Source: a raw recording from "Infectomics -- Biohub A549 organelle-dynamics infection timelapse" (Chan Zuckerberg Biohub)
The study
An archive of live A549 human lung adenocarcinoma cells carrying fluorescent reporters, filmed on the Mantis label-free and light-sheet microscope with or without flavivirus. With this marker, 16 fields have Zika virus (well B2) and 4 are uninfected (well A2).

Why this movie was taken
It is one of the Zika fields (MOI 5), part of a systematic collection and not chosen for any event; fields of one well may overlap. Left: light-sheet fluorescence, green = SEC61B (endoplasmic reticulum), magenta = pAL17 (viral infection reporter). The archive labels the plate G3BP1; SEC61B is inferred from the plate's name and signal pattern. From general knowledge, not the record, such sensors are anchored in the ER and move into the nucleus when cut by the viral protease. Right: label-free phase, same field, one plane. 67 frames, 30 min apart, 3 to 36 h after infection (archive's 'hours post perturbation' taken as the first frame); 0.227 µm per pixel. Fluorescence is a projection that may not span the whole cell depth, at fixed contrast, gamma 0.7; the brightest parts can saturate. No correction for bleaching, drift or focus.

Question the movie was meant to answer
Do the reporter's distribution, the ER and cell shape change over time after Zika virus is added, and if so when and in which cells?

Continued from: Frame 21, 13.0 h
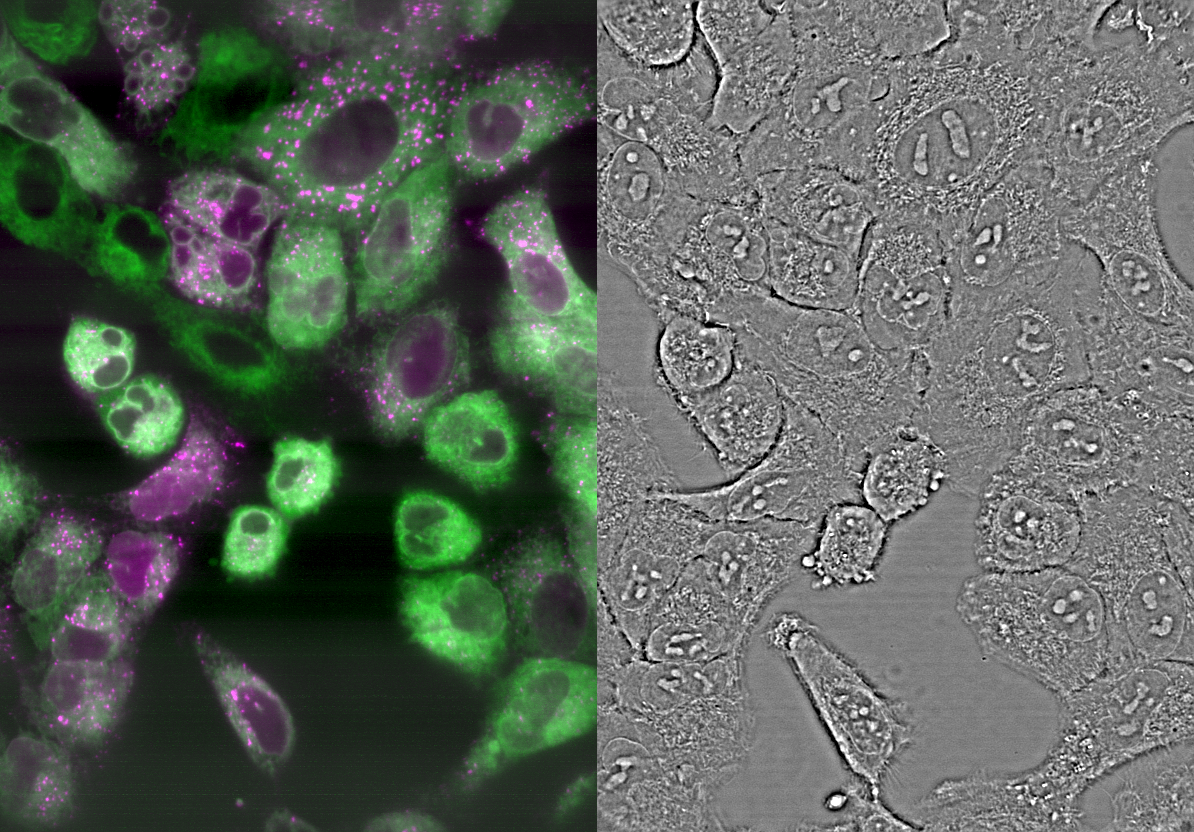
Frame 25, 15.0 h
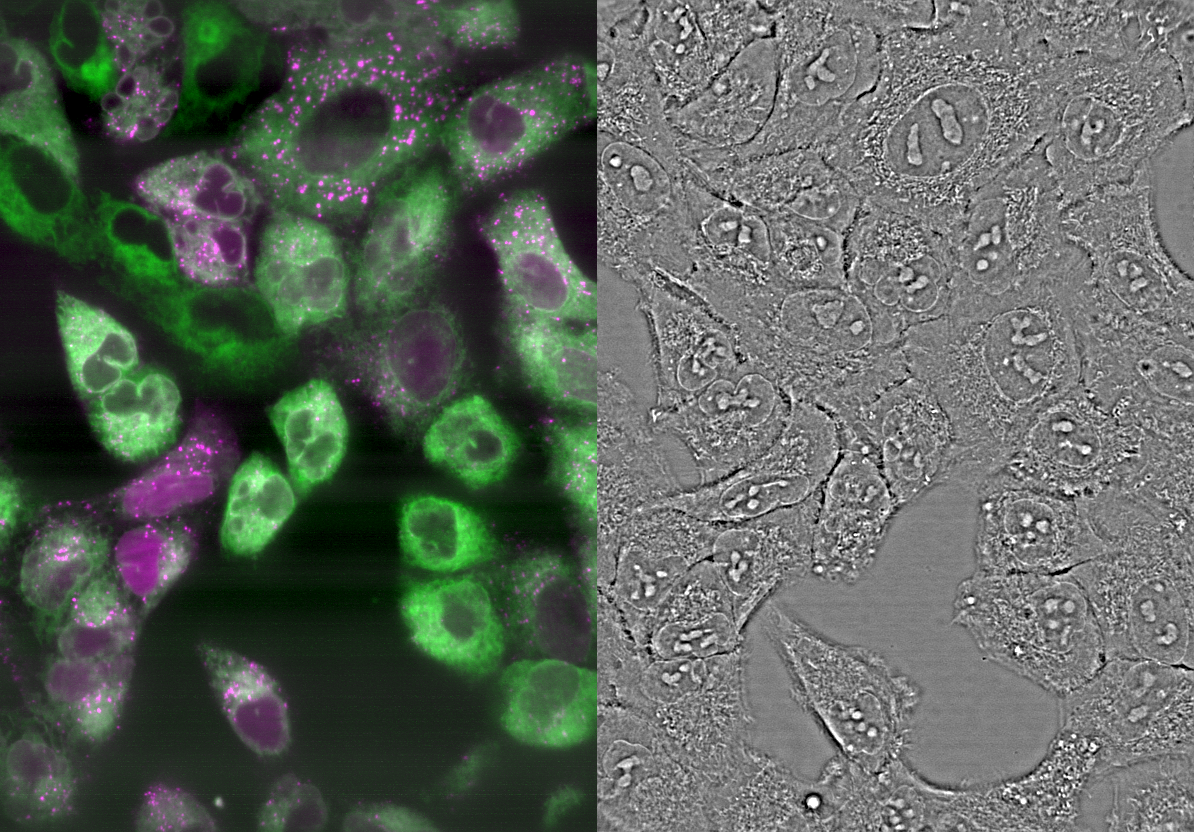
The SEC61B-bright sister pairs move from mitotic exit into early G1: they readhere and flatten, stretching into wedges or ovals as nucleoli become clear in phase. Their nuclei swell behind ER-marked envelopes. In the left pair, rounded compartments become lobes separated by thin folds, favouring one lobed nucleus per cell. The right pair's lower daughter still has small separate compartments at 15.0 h, as does the pAL17-rich cell at the top of the sheet, so mis-segregation with micronuclei is more likely there. Uninfected A549 cells in this dataset show such nuclei too, so this is not evidence of infection.

The rounded upper-left cell blebs at 13.5 h, and by 14.0 h a flat cell with a rebuilt nucleus lies in its place, probably a daughter. From 14.5 to 15.0 h its SEC61B concentrates beside that new nucleus. Post-mitotic ER recovery could do this, as could early virus-like remodelling, so persistence is the test. A nondividing neighbour at the top shows a fainter focus.

The lower nucleus at the gap's left edge stays pAL17-rich and looks denser as it narrows, making it the best protease candidate, though compaction of a high baseline remains plausible.

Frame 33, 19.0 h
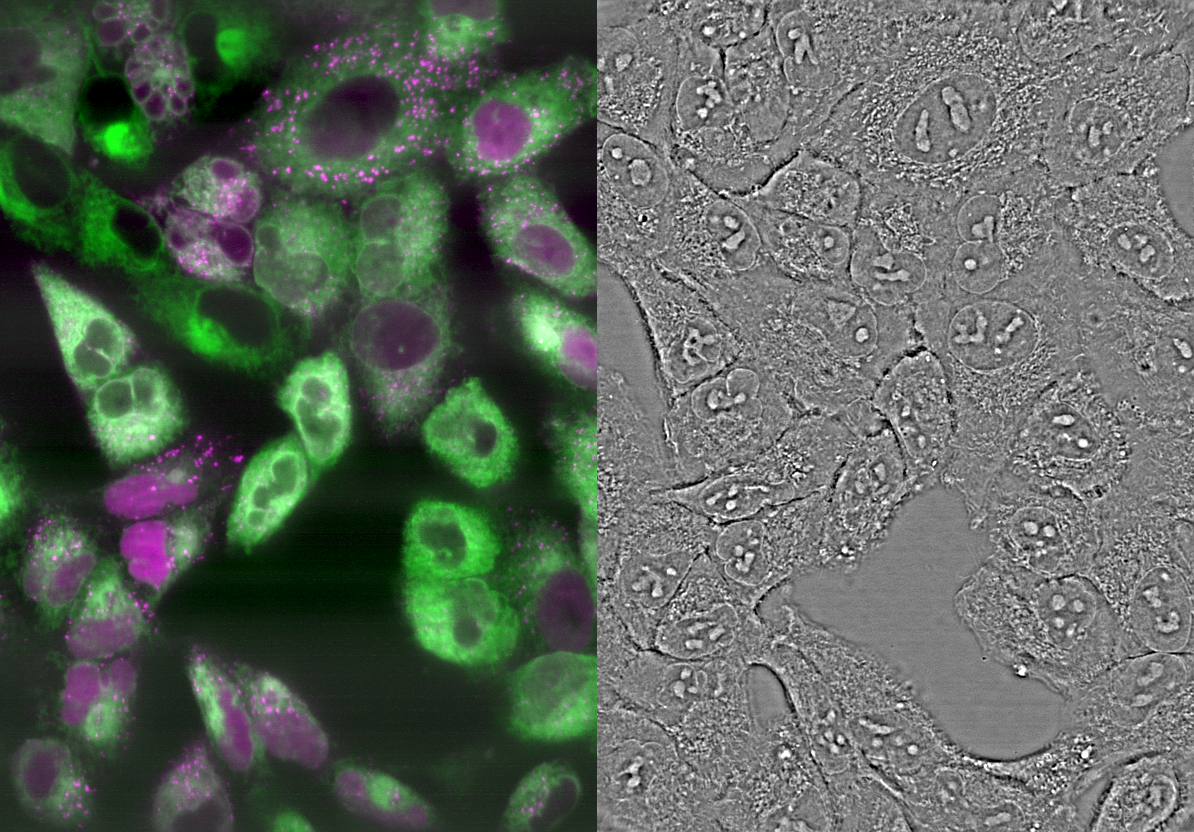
The ER is reorganizing in a way that fits Zika infection. In the upper-left cell flagged earlier, SEC61B passes the persistence test: by 17.0 to 17.5 h it has gathered into a compact mass beside the nucleus, still dense at 19.0 h while the surrounding ER is dim. A second upper cell builds a similar mass, and the elongated cell below them a looser one. In HeLa cells, Zika gathers ER into perinuclear replication compartments, whose number rises from about 16 h (PMC10754076). SEC61B overexpression or ER stress could look similar, and these cells carry too little pAL17 to report protease.

Two nondividing nuclei now give convincing reporter rises. In the upper-right cell, nuclear pAL17 roughly doubles from about 16 to 19 h without rounding or envelope breakdown. The lower nucleus at the gap's left edge, though high to start with, also roughly doubles between 12 and 19 h while keeping a similar outline, so narrowing alone does not explain it. Its upper neighbour changes little.

Division continues: a cell at the lower-right corner rounds on retraction fibres by 17.0 h, blebs at 17.5 h, shows a furrow at 18.0 h and re-spreads by 19.0 h. The multiple compartments in the top and upper-left daughters persist.

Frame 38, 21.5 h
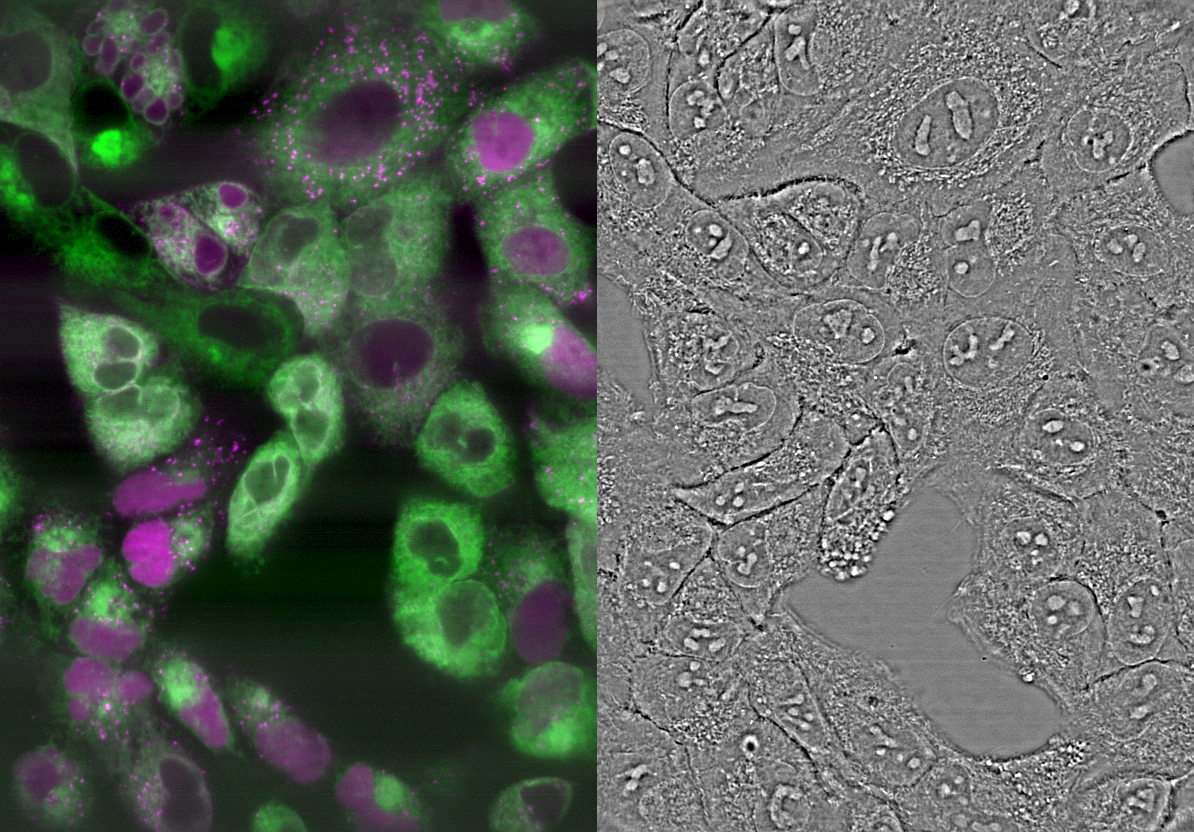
ER gathering beside the nucleus is spreading to more cells, now including some that carry pAL17. The right-edge cell condenses its SEC61B into a bright, rounded mass against its pAL17-filled nucleus, and several cells along the lower edge form compact patches at one nuclear pole. Zika replication could drive this, although polarized ER would look similar. The two dense upper masses persist, but the elongated cell's looser one disperses to a thin streak by 20.5 h, so that candidate now looks like transient reorganization.

The upper-right nucleus stays pAL17-rich, and the one below it fills somewhat more evenly without mitosis, so protease release is plausible but unproven.

Two cells look stressed. The upper-left sisters with multiple nuclear compartments draw in their margins, and dark gaps open in their ER, perhaps vacuoles. The lower SEC61B-bright sister at the gap fills with refractile vesicles or blebs at its free end from about 20.5 h, yet keeps its nuclear envelope. Infection or faulty division could explain either; neither cell has died.

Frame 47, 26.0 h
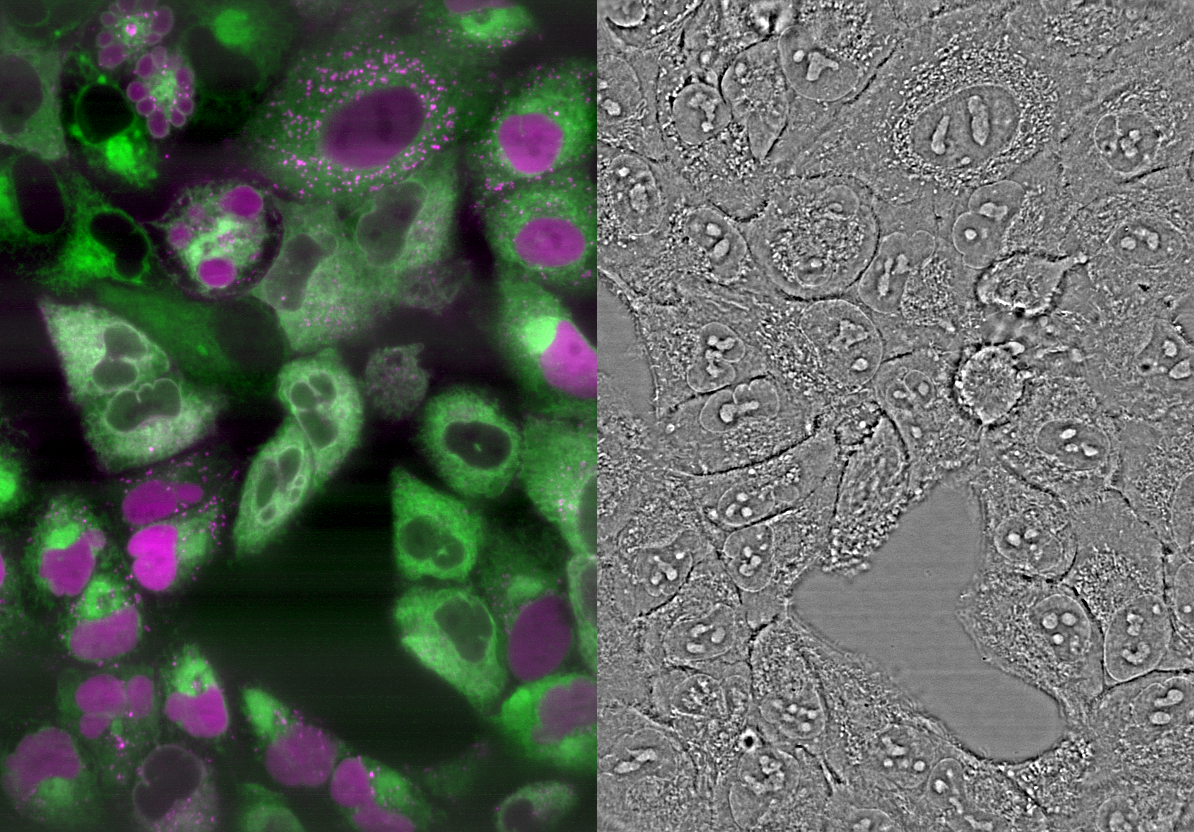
The infection reporter is now rising in many cells at once, the strongest sign so far of viral protease activity. The stressed upper-left sisters are the clearest: pAL17 in their nuclear compartments more than doubles between 22 and 26 h without envelope breakdown. Several lower-left nuclei, one at the lower right, and the right-edge nucleus also brighten, as does the lower of the two upper-right nuclei; the upper one holds its earlier rise. The large upper nucleus, which had dimmed to a low near 16 h, begins to refill, with outline and nucleoli intact, but at 26.0 h is only back near its 3 h level. In the right-edge and several lower-left cells, condensed SEC61B persists against pAL17-rich nuclei, so ER remodelling and reporter release now coincide, as Zika replication would predict.

Infection still has not stopped division everywhere. The pAL17-poor cell right of centre has an intact nucleus at 24.5 h, loses it and contracts on retraction fibres at 25.0 h, and is two rounded cells by 26.0 h.

The stressed sisters lose their dividing boundary between 24.0 and 24.5 h, then round up as one outline around a shared ER mass. Fusion is likely, though overlap is possible. The lower SEC61B-bright sister survives with fewer refractile vesicles, so its stress looks partly reversible.

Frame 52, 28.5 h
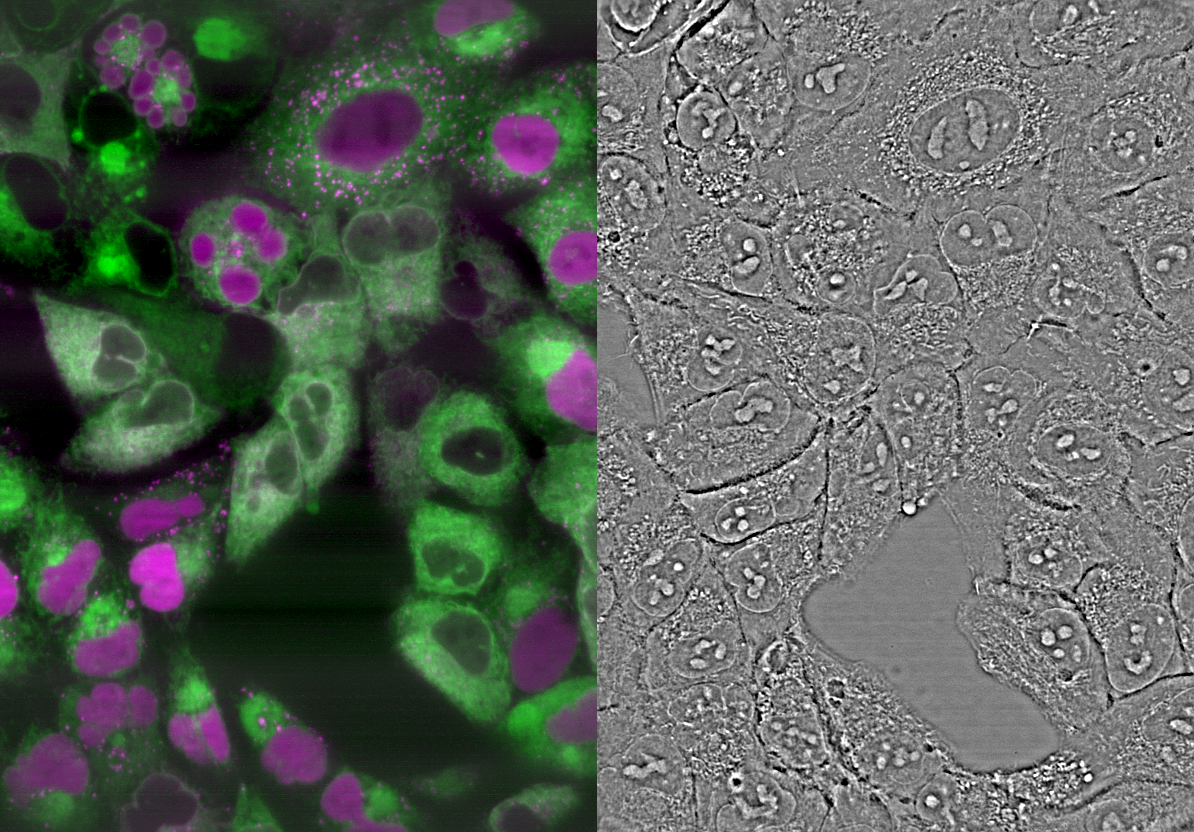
ER condensation beside the nucleus continues in several cells, fitting progressive Zika remodelling. In the mid-left cell with a dark nucleus, SEC61B draws in from a broad patch to a compact mass, leaving a thin nuclear rim. A cell at the top develops a denser, sharper mass over the same hours. Both carry too little pAL17 to report protease. The right-edge cell keeps its ER mass and pAL17-rich nucleus together. The large upper nucleus goes on filling and now exceeds its 3 h level, without rounding or losing its outline, so its rise is sustained and fits protease release.

The probable fused sister cell keeps its pAL17-filled nuclear compartments, but its ER does the opposite: the bright shared mass loosens into an even haze by 27.5 h, then the cell's round margin flattens by 28.5 h as the compartments draw closer. Its condensation was therefore reversible, perhaps a shape or stress response rather than a stable replication site.

The new daughters right of centre respread by 26.5 h and rebuild nuclei, showing that mitosis still completes. Their faint nuclear pAL17 fits import at mitotic exit. The stressed SEC61B-bright sister loses most refractile vesicles, supporting recovery.

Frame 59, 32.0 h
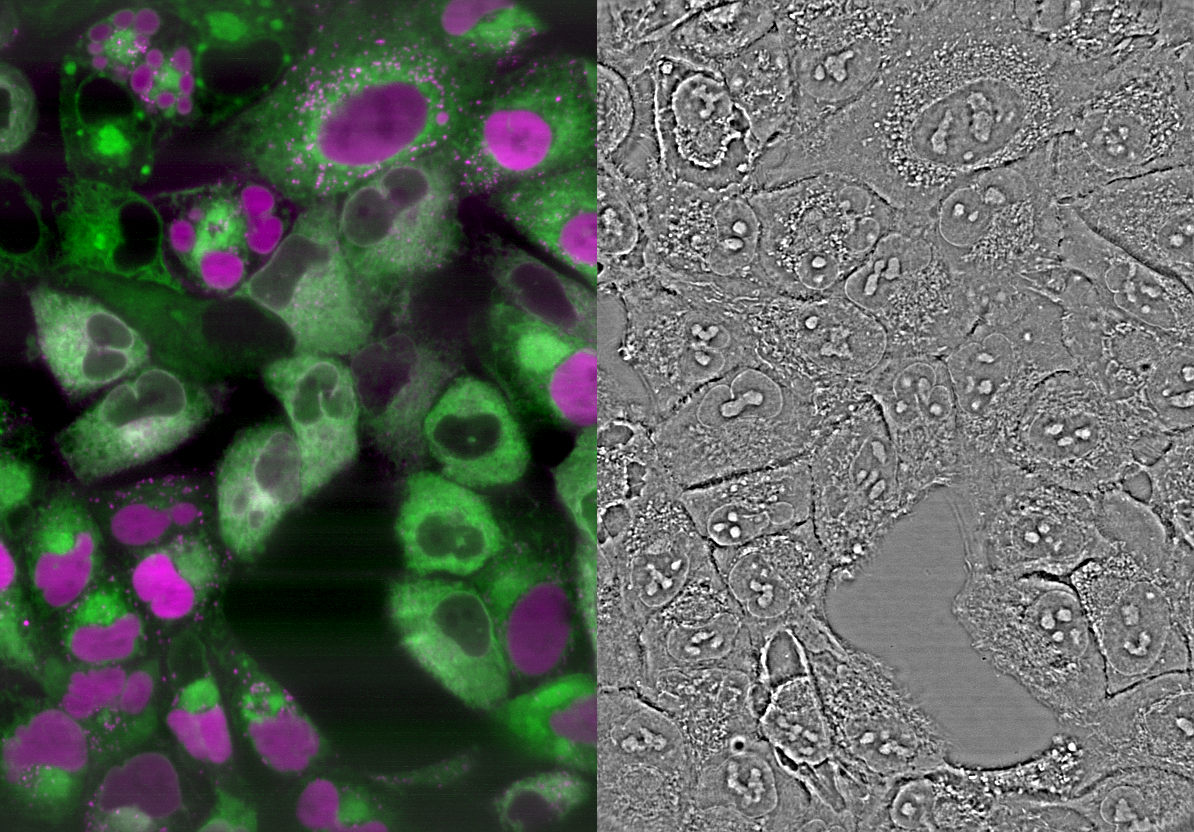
ER remodelling is proving dynamic rather than one-way. The probable fused sister cell rebuilds its central ER mass: its SEC61B haze is even until about 30.0 h, then from 31.0 h draws in between the pAL17-filled nuclear compartments, leaving thin strands and ER-poor gaps at the periphery. The mid-left cell with a dark nucleus does the reverse, its compact mass loosening from 31.0 h into a wider network with a small remaining focus, so my reading of progressive Zika remodelling there was too strong. In HeLa cells Zika's ER clusters grow and merge independently of microtubules and actin (PMC10754076); what disperses this mass is unknown, with ER stress only one possibility. Two lower SEC61B-bright sisters start gathering ER beside their nuclei from 30 to 31 h, and the one at the gap shows a first nuclear pAL17 tint.

The upper-left cell keeps its dense mass, and by 31.5 to 32.0 h its margin contracts into a thick, wrinkled outline. This could be early virus-induced damage; death is not shown. A lower-left cell also narrows as gaps open beside it. The large upper nucleus fills further, nucleoli intact.

Mitosis still begins: a left-edge cell, flat at 30.5 h, is a sphere by 31.5 h with layered ER around a dark core.

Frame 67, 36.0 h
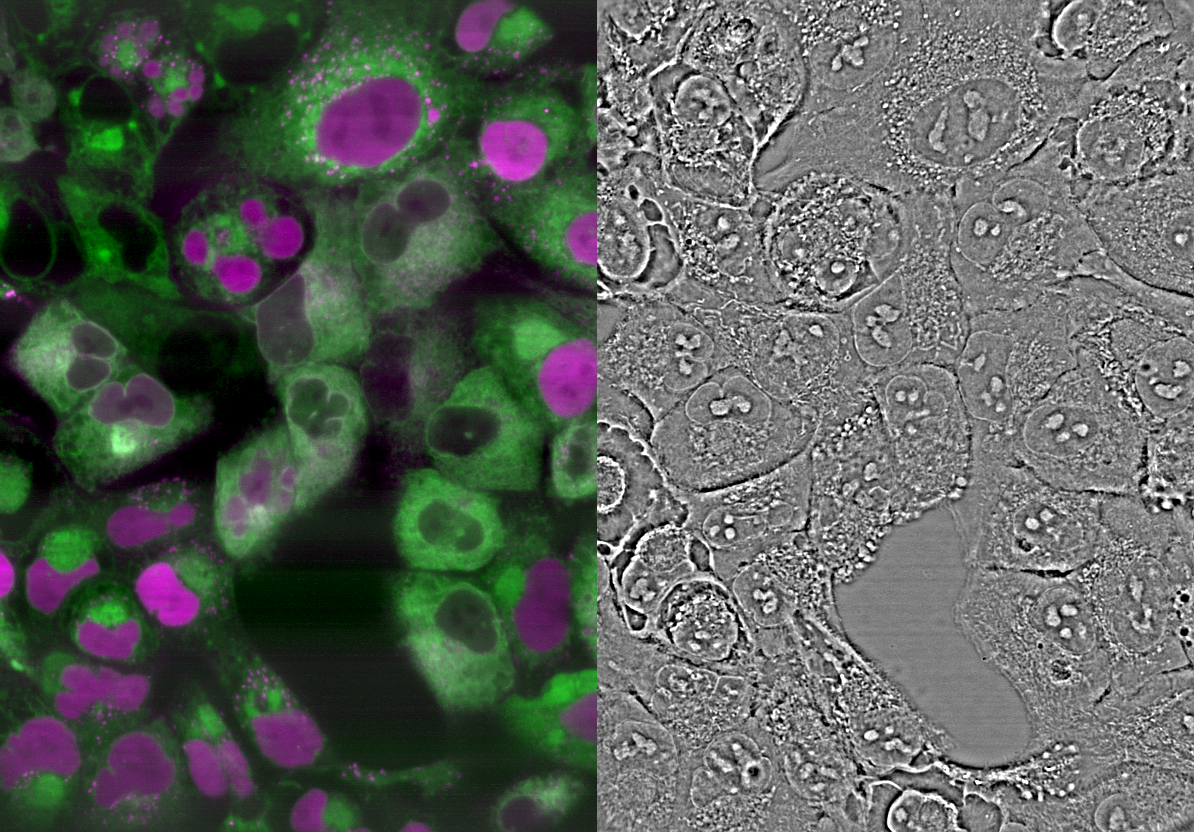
Two SEC61B-bright cells now give a clean sign of viral protease activity, because their nuclei started nearly empty. In the lower sister at the gap, nuclear pAL17, already rising at 32.0 h, reaches nearly three times its 28 to 29 h level by 35 h. The lower cell of the mid-left pair follows: its SEC61B condenses by 32.5 to 33.5 h, and its nucleus fills only from about 34 h, staying fainter. Neither rounds or loses its nuclear envelope, so import at mitotic exit cannot explain the rise. My early suggestion that such cells may be unable to report was wrong for these two. The gap sister's ER focus softens after 34 h while nuclear pAL17 stays; the mid-left one remains compact. Their sisters remain low, so timing differs between adjacent cells.

Damage also spreads. By 35.5 to 36.0 h the fused cell rounds, its ER thinning around dark gaps although its nuclear compartments persist. A lower-left cell and the brightest upper-right one thicken at their margins. Their pAL17-filled nuclei stay bounded, which fits infection-driven stress better than mitosis; death is not shown.

The left-edge sphere stays round to 35.0 h and is two small bodies at 36.0 h, probably a division slowed to over four hours. A pAL17-poor cell at the right edge rounds at 32.5 h and blebs at 35.5 h; slow mitosis or death are both possible.

